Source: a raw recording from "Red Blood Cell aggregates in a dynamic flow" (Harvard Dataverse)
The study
The authors developed an automatic method to detect red blood cell aggregates in microfluidic flow. Human red cells in their own plasma are sheared by a second, co-flowing stream in a microchannel. The collection covers two samples, three hematocrits (5, 10, 15%) and five flow rates (5 to 35 µL/hr), one recording each; sample and temperature are confounded (#6 at 23 °C, #11 at 37 °C).

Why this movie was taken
It is the sample #11, 37 °C, 10% hematocrit, 20 µL/hr condition (listed shear rate 17.1/s). Transmitted light, 20X, cropped to the blood layer (entraining fluid above, wall below; inferred). The tint is the authors' detection, not a stain: it codes object size in each frame, indigo/blue (smallest) through cyan, green, yellow and orange to red (largest); order inferred, limits unknown. Black circles appear to mark centroids. Touching cells may be tinted as one object, so a colour change need not mean binding or break-up. About 0.54 µm/pixel (inferred). 60 frames, 0.125 s apart, subsampled from 160 to 8 frames/s, so individuals may not be trackable between frames. Flow is right to left (inferred). Motionless specks are probably dirt. Time since flow onset is unknown; no stimulus is recorded.

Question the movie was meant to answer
What sizes of red cell objects are detected in the flowing blood layer under this condition, and does their range change over the recording?

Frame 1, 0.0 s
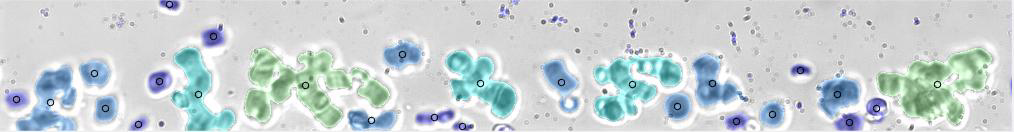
Human red blood cells suspended in their own plasma are reversibly joining into aggregates while a co-flowing stream drags the blood layer along the channel. Plasma macromolecules, chiefly fibrinogen, are known to promote this adhesion, through bridging or depletion attraction. Contact lets the deformable discs stack into rouleaux and branching clusters. Collisions in flow build these up, while shear pulls weakly held cells apart, so aggregate size reflects the balance between the two. The recording probes that balance at 37 °C, 10% hematocrit and a listed shear rate of about 17/s. In a two-stream microchannel study at this hematocrit, aggregates were largest below about 10/s and smaller, but not abolished, above it (PMC6053157).

Here the population is mixed. Small objects, probably single cells or small overlapping groups like the compact one in the close-up, travel beside lobed clusters. The two largest clusters, in a middle size class, span roughly 65–80 µm at the inferred scale; none reaches the highest classes. Their irregular outlines and internal gaps suggest loosely joined cells and short stacks rather than long, regular rouleaux. Most cells lie toward the wall, with few in the fluid above, as expected for a layered flow. A single frame cannot show whether touching cells are adherent, or whether aggregation and break-up are balanced.

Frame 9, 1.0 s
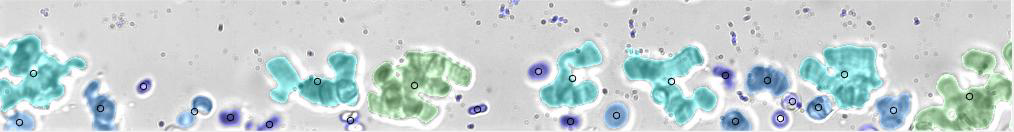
The red cell layer keeps flowing past with cells and clusters mixed, and contacts are both lost and gained within single steps. Early on, a branched cluster and the one trailing it were detected as a single, higher-class object, but by 0.25 s they were two again. Near 0.9 s another such object, at the upstream edge, separated the same way. Shear may have pulled apart a weak bridge, but overlap in projection could look identical. One case shows how easily: a likely single cell high in the layer moved steadily at about 0.18 mm/s, was counted as part of a faster cluster at 0.25 s, then was separate again.

Other contacts last longer. One compact, lobed cluster can probably be followed from 0.4 to 1.0 s at roughly 0.25–0.3 mm/s, which favours adhesion over chance overlap. At 0.9 s a banded, T-shaped stack lay just behind it; by 1.0 s the stack had probably caught up and joined, raising the cluster's class. Transversely banded arms in several clusters support short face-to-face stacks joined into branched networks. Small objects persist alongside, and the size range at 1.0 s matches the start, giving no sign of net growth or dispersal.

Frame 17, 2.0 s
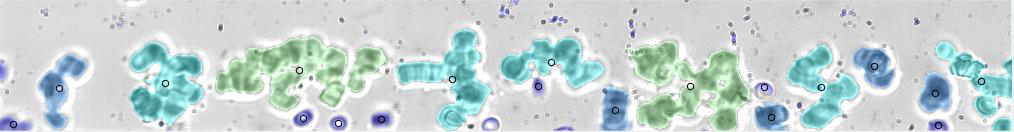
The red cells now form longer chain-like networks that hold together for about 0.1–0.3 s, so the largest detected objects swing widely while the typical population barely changes. The compact cluster and its new stack probably linked to the cluster ahead at 1.1 s. The pair stayed one object, lengthening from about 80 to 90 µm, until 1.4 s, then parted.

Two networks reached the second-highest class, the largest so far. The first, at 1.5 s, had by 1.6 s become two clusters and perhaps a freed rod. The second built up between 1.6 and 1.8 s, when a middle-class cluster and three short, banded stacks just behind it probably met end to end. It was still one object at 1.9 s, stretched from about 145 to 165 µm with its necks thinner, and by 2.0 s had divided into a middle-class network and a smaller cluster. Shear probably drew out the few-celled necks until one yielded, though passing overlap would look the same.

The stacks that built this chain are probably short rouleaux, the units that also form the networks' arms. Small objects, probably single cells, persist near the wall. By 2.0 s the largest objects are again middle-class, which suggests fluctuating contacts in a changing sample rather than sustained growth.

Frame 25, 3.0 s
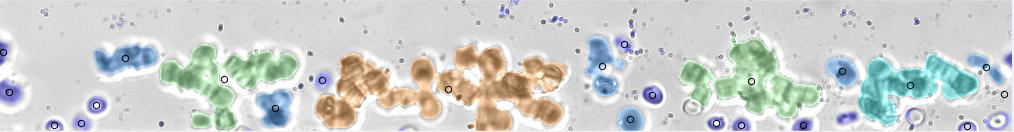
The red cells briefly built their largest network so far and then lost it, so the upper end of the size range fluctuates while small and middle-class objects persist. At 2.3 s two neighbouring middle-class clusters were counted, probably with smaller stacks, as one open network about 165 µm long, wholly in view and the first in the highest size class. By 2.4 s it had apparently divided into a middle-class network of about 110 µm and smaller clusters behind. Second-highest-class networks followed at 2.6 s and again now, roughly 120 and 135 µm long; at 2.9 s nothing exceeded the middle classes. The present network probably formed from two or three middle-class clusters that were next to one another just before. Its transversely banded lobes are short rouleaux joined by narrow bridges.

The flow suggests how contacts arise. A likely single cell high in the layer moved at about 0.37 mm/s and one near the wall at about 0.22 mm/s, but another at the same height as the first moved at only 0.16 mm/s. Depth in the channel therefore probably matters as well as distance from the wall. Such differences let cells catch up and touch, then strain the bridges between them, and also let cells overlap in projection. The quick return to lower classes argues against sustained growth.

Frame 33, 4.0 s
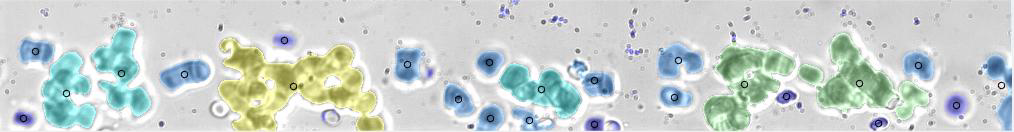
The red cells show two grades of attachment: compact stacks hold while the links between clusters change. One cluster with a coarsely banded lobe near the wall can probably be followed from 3.5 to 4.0 s, moving at about 0.27 mm/s. It was a separate middle-class object at 3.6 s, part of a second-highest-class network about 130 µm long at 3.9 s, and at 4.0 s that network was counted as two middle-class clusters. The lobe stayed attached throughout. Large face-to-face contact is one possible reason, but force measurements on cell pairs in plasma found that the pulling force rises as contact area shrinks (PMC9763627). Links may instead fail because the drag on whole clusters concentrates on few cells there, or because they were only overlap.

A network of about 170 µm at 3.4 s had similarly given way to smaller objects by 3.5 s, and an open, two-armed cluster at 3.9 s probably became two pieces at 4.0 s. Two second-highest-class networks appeared together at 3.9 s, a first, but at 3.6 s none exceeded the middle class. With small objects always present, the upper limit is still fluctuating rather than rising.

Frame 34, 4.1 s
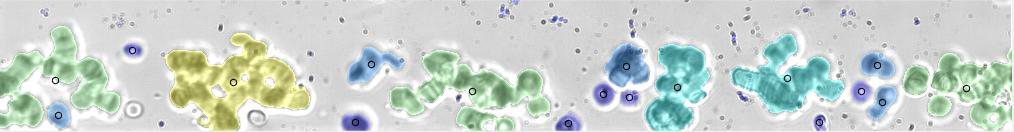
The red cell clusters exchange partners in both directions within one 0.125 s step, so linking and parting coexist along the layer. One middle-class cluster and the small objects flanking it at 4.0 s, shifted downstream by the usual drift, match a single larger chain of about 85 µm now; the two clusters leading the flow likewise probably became one. Meanwhile the two clusters left by the network's separation have each dropped a size class. The trailing one probably lost a short chain, and a small object nearby apparently became two, likely single cells. Overlap could mimic any of these changes.

The largest network kept its class and internal gaps while moving at about 0.25 mm/s, but looks more compact. Shear may be folding or turning it on flexible joints. Most of the close-up's change is simply flow carrying one cluster away and smaller cells in. The size range is essentially unchanged.

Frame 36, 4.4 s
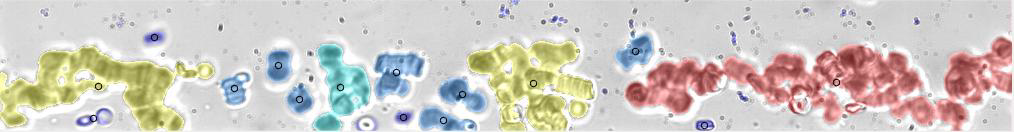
The red cells have now linked into the largest network so far, the second to reach the highest size class and longer than the one at 2.3 s. At 4.3 s, several of the middle-class clusters and small objects seen at 4.1 s were counted as one chain about 160 µm long, joined by a banded rouleau, with a second large network close behind. By 4.4 s that chain had apparently divided. A stack at its front came off, the middle kept what is probably the same rouleau, and its rear now belongs to the follower, making an object over 200 µm long that runs out of view.

This looks like partner exchange at narrow contacts, with the compact stacks surviving, although overlap could mimic it. Much of the new size arrived from upstream as a denser patch: cells now cover about 32% of the view, against about 26% at 4.1 s, so shear may not have let clusters grow in place. Further ahead, a pair of short stacks probably came apart, and small objects persist. The size range has therefore widened upward beyond the earlier fluctuations, but so far in only one frame.

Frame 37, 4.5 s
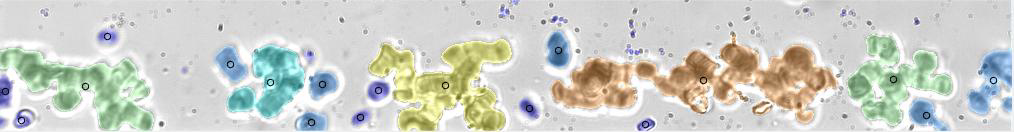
The longest red cell network has given way within a single 0.125 s step, so the highest size class did not persist. Allowing for drift, its front matches a second-highest-class network about 150 µm long, while its rear is now a separate lobed cluster of about 55 µm with small objects beside it. Many lobes survive on both sides, supporting failure of a narrow bridge rather than dispersal into single cells, although loss of overlap would look the same.

Joining continues elsewhere. The mid-layer cluster apparently gained a small neighbour, and the network behind it has extended forward, probably taking up small objects just ahead. A likely single cell behind that network may have been shed.

The leading network's lower class does not show break-up, because it is partly leaving view; its trailing cells seem to have folded closer. The upward widening seen at 4.4 s therefore looks transient.

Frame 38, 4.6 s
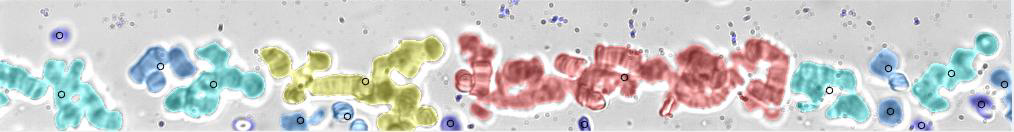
The red cells have relinked into a highest-class network one step after the last one gave way. The network of about 150 µm kept its train of banded lobes while moving downstream and now measures about 180 µm, wholly in view. A small object just ahead probably joined its front. The cluster behind likely lost its leading stacks to its rear, since that cluster is now smaller and lower-class. The close-up's banded stacks, meeting at an angle around a plasma-filled gap, are probably those newcomers. Edge-to-side contact between rouleaux would give this open corner, though overlap in depth could give the same outline.

Shear is probably straining the cluster ahead: it lengthened from about 75 to 100 µm, exposing a banded rod at mid-length, while a lobe near the wall apparently came off as a small object. Small cells persist. The 4.4 s widening was therefore not a single excursion, but this dense patch alone does not show sustained growth.

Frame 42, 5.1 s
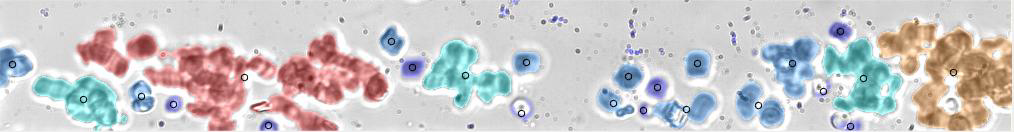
The red cell network is swapping clusters at both ends, which keeps it in the highest size class for three frames (4.9–5.1 s), the longest run so far. At 4.8 s the cluster under strain apparently parted near its banded rod. Its rear probably joined stacks shed by the network, and by 4.9 s they had relinked, making about 220 µm. At 5.0 s a front cluster had likely left while lobes joined behind; by 5.1 s that tail was separate again.

Shear probably drives this turnover. One likely single cell high in the layer travelled at about 0.63 mm/s throughout, against 0.27 mm/s for a cell near the wall. It apparently met a chain, left it, met the network's tail and left again, whether by brief contact or overlap.

Visible gaps within the present network mean its class overstates adhesion. Upstream, a two-armed cluster has probably dispersed into small objects, so break-up is not confined to bridges between large clusters. Sustained growth remains unproven.

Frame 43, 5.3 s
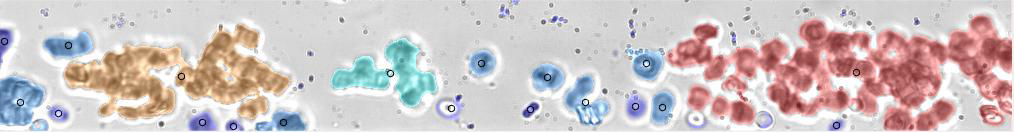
The red cells have moved the highest size class from one network to another: the leading network lost cells at its edges while clusters upstream linked up. Allowing for drift, the leader's banded middle and rear survive as a second-highest-class network about 120 µm long, wholly in view, so its drop is not caused by leaving the field. A front lobe probably became the small object just ahead, and the portion trailing near the wall probably became separate small objects. Slower flow there could have pulled that portion behind, although lost overlap would look similar.

Upstream, the two-armed object, the middle-class cluster and the network behind it now form one highest-class object spanning over 180 µm and running out of view. The plasma gap between the last two has probably narrowed as they met, and more stacks arrived from upstream. Visible spaces around several included cells suggest proximity is being counted with adhesion. Small objects persist, so this remains redistribution within a dense patch, not proof of sustained growth.

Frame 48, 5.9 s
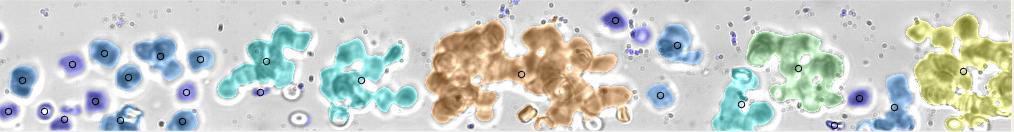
The red cells' largest network came apart in stages, and its compact core outlasted its attachments. At 5.4 s its front shed stacks that became separate small objects, while more cells joined from upstream. It reached about 200 µm at 5.5 s, though a trailing arm already looked barely connected. By 5.6 s it had divided into a branched cluster, a core in the second-highest class, and pieces of the arm. The core persists, lengthening from about 90 to 110 µm as it probably takes up stacks behind and shear stretches its waist. The branched cluster is now two, and the earlier leader also parted at its waist.

This favours failure at narrow bridges, although lost overlap could contribute. Three small clusters linked only briefly at 5.6 s. Nothing has been in the highest class since 5.5 s, but another large cluster is entering and the layer is about as crowded as at 5.3 s, so the dense patch has not clearly passed.

One distinctive banded object toward the wall moved at about 0.4 mm/s throughout, faster than the 0.27 mm/s of the wall-side cells followed earlier. Cells at similar heights but different depths probably travel at different speeds.

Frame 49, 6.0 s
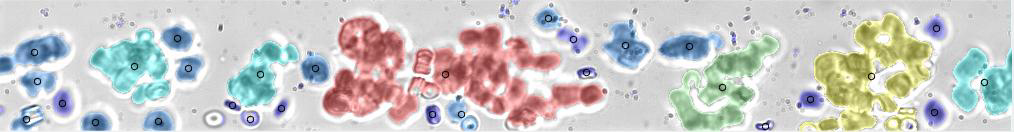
The compact red cell core has re-entered the highest size class by gaining length at its rear. Its front lobe and waist moved as expected for a drift of about 0.4 mm/s, but its trailing end lagged, so the network grew from about 110 to 150 µm. Slender arms now extend behind it. Some probably come from small clusters that were just upstream, and shear may also be drawing the rear out, although overlap could add apparent length. The close-up mainly shows the dense core flowing out and these arms, plasma gaps and separate small cells arriving.

The waist has opened around an upright banded stack that was not counted, so the front and rear lobes may now be weakly joined. Upstream, the two-armed cluster probably shed an elongated stack from its upper front edge while meeting a neighbour near the wall. The next large cluster kept its class.

The upward widening has therefore recurred while the layer is still crowded, but one frame does not establish sustained growth.

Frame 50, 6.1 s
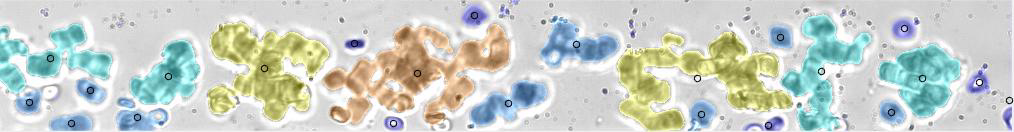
The largest network has failed at its opened waist, so the red cells' return to the highest class lasted a single frame. Allowing for about 0.4 mm/s drift, its front lobe matches a separate cluster of about 65 µm and its rear a second-highest-class network of about 100 µm. This supports the weak join suspected earlier, although lost overlap could contribute. The rear also probably shed its lower trailing arm, now an elongated stack behind it near the wall, where slower flow could have held it back.

Linking continues upstream. The two-armed cluster has probably joined the front of the large cluster behind it by a thin upper bridge, while that cluster's rear became a separate, lower-class object. Two small objects ahead of them likely met end to end. The close-up mainly shows the denser rear flowing in, with plasma gaps persisting.

Shear is again redistributing stacks, with small objects still present and no sustained growth.

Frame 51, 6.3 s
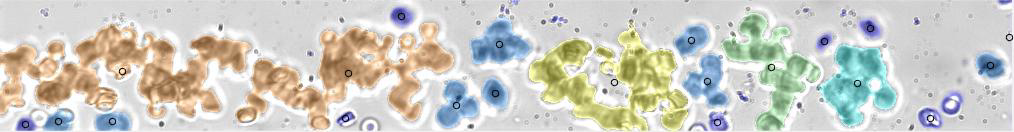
The red cells are linking again at the front of the patch. The lobe shed at 6.1 s has probably joined the two smaller clusters ahead of it, forming a second-highest-class network with over 130 µm in view as it begins to leave the field. The compact core keeps its own class behind a narrow plasma gap and, with its front arm extended, spans nearly 120 µm. Its dense middle survives while its outline changes, with narrow-necked arms and probably single discs at its rear. The elongated stack trailing near the wall has probably parted into two small objects.

The pair that linked upstream remains one object, but its contact seems to have moved. The thin upper bridge is gone and cells near the wall now connect the halves, probably including the small object between them earlier. Such replacement could keep a network together after one weak contact fails, although overlap could mimic it. Small cells persist and nothing is in the highest class, so exchange still fits better than sustained growth.

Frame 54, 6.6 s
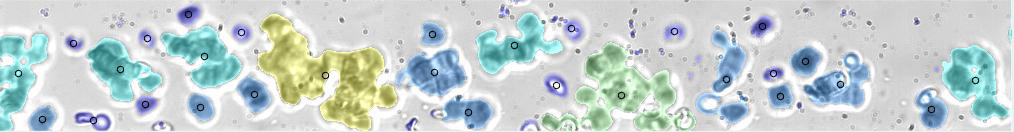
The compact core has finally given way, and the largest networks are being reduced to middle-class clusters. By 6.4 s the core had probably parted where its banded front stack met the denser body, leaving a bent rouleau-like chain and a lobed cluster. The front network was meanwhile leaving view.

Linking continued behind it. The pair joined near the wall probably took up two small clusters at its rear, making a second-highest-class network of about 120 µm at 6.4 s. At 6.5 s such a network spanned about 130 µm, with stacks probably gained ahead and lost behind. By 6.6 s it had probably divided into a smaller cluster and an arched one of about 75 µm, now the largest object. Overlap could mimic these exchanges.

Sparser short stacks and single cells arriving upstream probably leave fewer partners for relinking, so the lower upper limit need not mean stronger break-up.

A likely single cell high in the layer moved at about 0.3 mm/s throughout, slower than the core's 0.4 mm/s at 6.0–6.1 s, so cells and clusters here do not share one drift.

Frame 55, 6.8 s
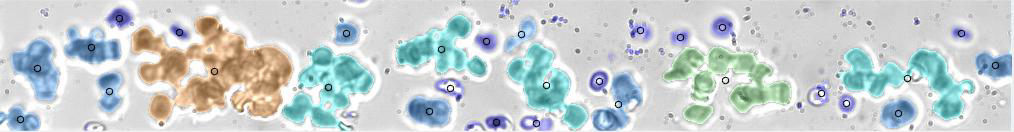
The red cells are relinking despite the sparser supply, so the second-highest class has returned after one step. The arched cluster probably contributes much of the new network, about 85 µm long and more compact. A drift near 0.3 mm/s places it beside small objects and a banded stack ahead, likely partners. Its dense stacks now sit against lobes across narrow plasma gaps, and part of its rear may have passed to the adjoining cluster, so exchange or overlap could mimic simple gain.

Upstream, a clearer match shows four neighbouring small and lower-class objects meeting as one branched network of about 65 µm, with a short banded rod at its rear. Between these networks, a branched cluster dropped a class, probably shedding lobes at its rear and near the wall.

Linking and parting therefore still coexist, which weakens my suggestion that fewer arriving cells were limiting relinking. Small objects persist, and the highest class remains absent.

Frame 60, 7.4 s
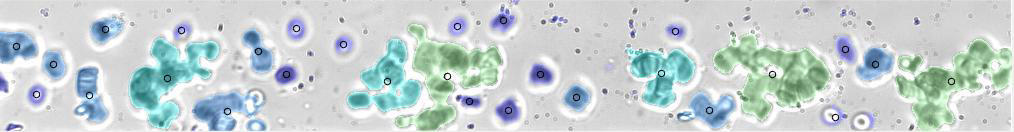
The red cell networks keep failing and relinking, but nothing larger than middle-class objects has formed since the big network left. That network kept its class to 7.0 s, with a banded rouleau at its rear, probably taken from the cluster behind. Its exit explains the drop in the upper limit by 7.1 s, so this is not evidence of break-up.

Upstream, the branched network seen at 6.8 s had split into about four pieces by 6.9 s, and some probably relinked by 7.0 s. Mid-layer, a cluster gained cells near the wall, spanned about 75 µm at 7.3 s, then probably lost a lagging wall-side portion. Another, of about 95 µm, shed its front; its arched, denser rear survived. Overlap could mimic these exchanges.

Two likely single cells at similar height moved at about 0.24 and 0.19 mm/s throughout, while another at that height moved at about 0.37 mm/s until 7.1 s. They probably lay at different depths, so cells can pass one another in projection without touching.

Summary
Plasma macromolecules are known to promote reversible red cell adhesion. Flow brings cells together while shear strains their contacts. Here, banded face-to-face stacks, probably short rouleaux, joined into branched networks through narrow bridges, and single cells or small groups were always present.

Until about 1.4 s the largest objects were middle-class. From 1.5 to 4.3 s, second-highest-class networks of roughly 120–170 µm appeared and parted, often within 0.1–0.3 s, and one network of about 165 µm reached the highest class in a single frame at 2.3 s. At 4.4 s a denser patch brought a longer one, over 200 µm. Networks of that class recurred at 4.6, 4.9–5.1, 5.3–5.5 and 6.0 s as clusters apparently exchanged partners. A compact core outlasted many of its attachments, but its opened waist failed by 6.1 s and the core itself by 6.4 s. Second-highest-class networks were present at 6.1–6.5 and 6.8–7.0 s, the last leaving view by 7.1 s. At 7.4 s the largest objects were middle-class again. Overlap in depth could mimic any individual joining or parting.

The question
Partly answered. Detected objects ranged from probable single cells to networks over 200 µm long. The lower end persisted, while the upper end changed: middle classes until about 1.4 s, intermittent second-highest class from 1.5 s with one highest-class frame at 2.3 s, highest class intermittently from 4.4 to 6.0 s, then middle classes again by 7.1–7.4 s. The clearest frames are 0.0, 2.3, 4.4, 5.1, 6.0 and 7.4 s. The range therefore widened and returned, without sustained growth or dispersal.

True aggregate sizes remain uncertain: class limits are unknown, neighbouring or overlapping cells can be counted together, and networks crossing the field edge are truncated. A two-stream microchannel study of this kind also reported overlap between aggregates at different depths (PMC6053157). One 7.4 s recording of a changing sample cannot separate aggregation from uneven supply.

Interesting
1. Compact stacks often outlasted narrow links (3.5–4.0, 5.4–6.1 s), so shear may mainly trim networks into rouleaux. Larger adhesive area is not a sufficient explanation, because the force needed to separate cell pairs in plasma rises as their contact shrinks (PMC9763627); drag from whole clusters concentrated on a few cells at a neck is an alternative. Moderate confidence in the pattern, low in the cause. Tracking at the original 160 frames/s, with stepped shear and varied fibrinogen, would test whether neck width predicts failure.

2. Most of the largest networks came with a dense patch (about 4.3–6.0 s), and largest-object size rose with the fraction of the view covered by cells (rank correlation about 0.8, partly built in because large objects cover more). Yet coverage peaked at 6.1 s, after the highest class was last seen. In the same sample, a 15% hematocrit recording at a similar listed shear rate (20/s) had far larger detected objects, as did a 10% recording at 8/s, so both cell density and shear probably matter, with crowding also merging detections. Moderate confidence in the association, low in the cause. Longer recordings at several positions could compare local hematocrit with object size.

3. Cells near one another in projection moved at different speeds (0.37 and 0.16 mm/s near 2.4 s; 0.63 and 0.27 mm/s at 4.9–5.1 s), on top of an average rise from about 0.1 mm/s at the wall to 0.3 mm/s higher in the layer. At 0.25 s a slow cell was counted with a passing cluster and then was separate again. One linked pair apparently replaced its bridge (6.1–6.3 s). Speed differences may both create and break contacts, with spare contacts preserving networks. Moderate confidence in the speed differences, low in their effect. Depth-resolved high-speed imaging, with cells in non-aggregating buffer as a control, would separate adhesion from overlap.

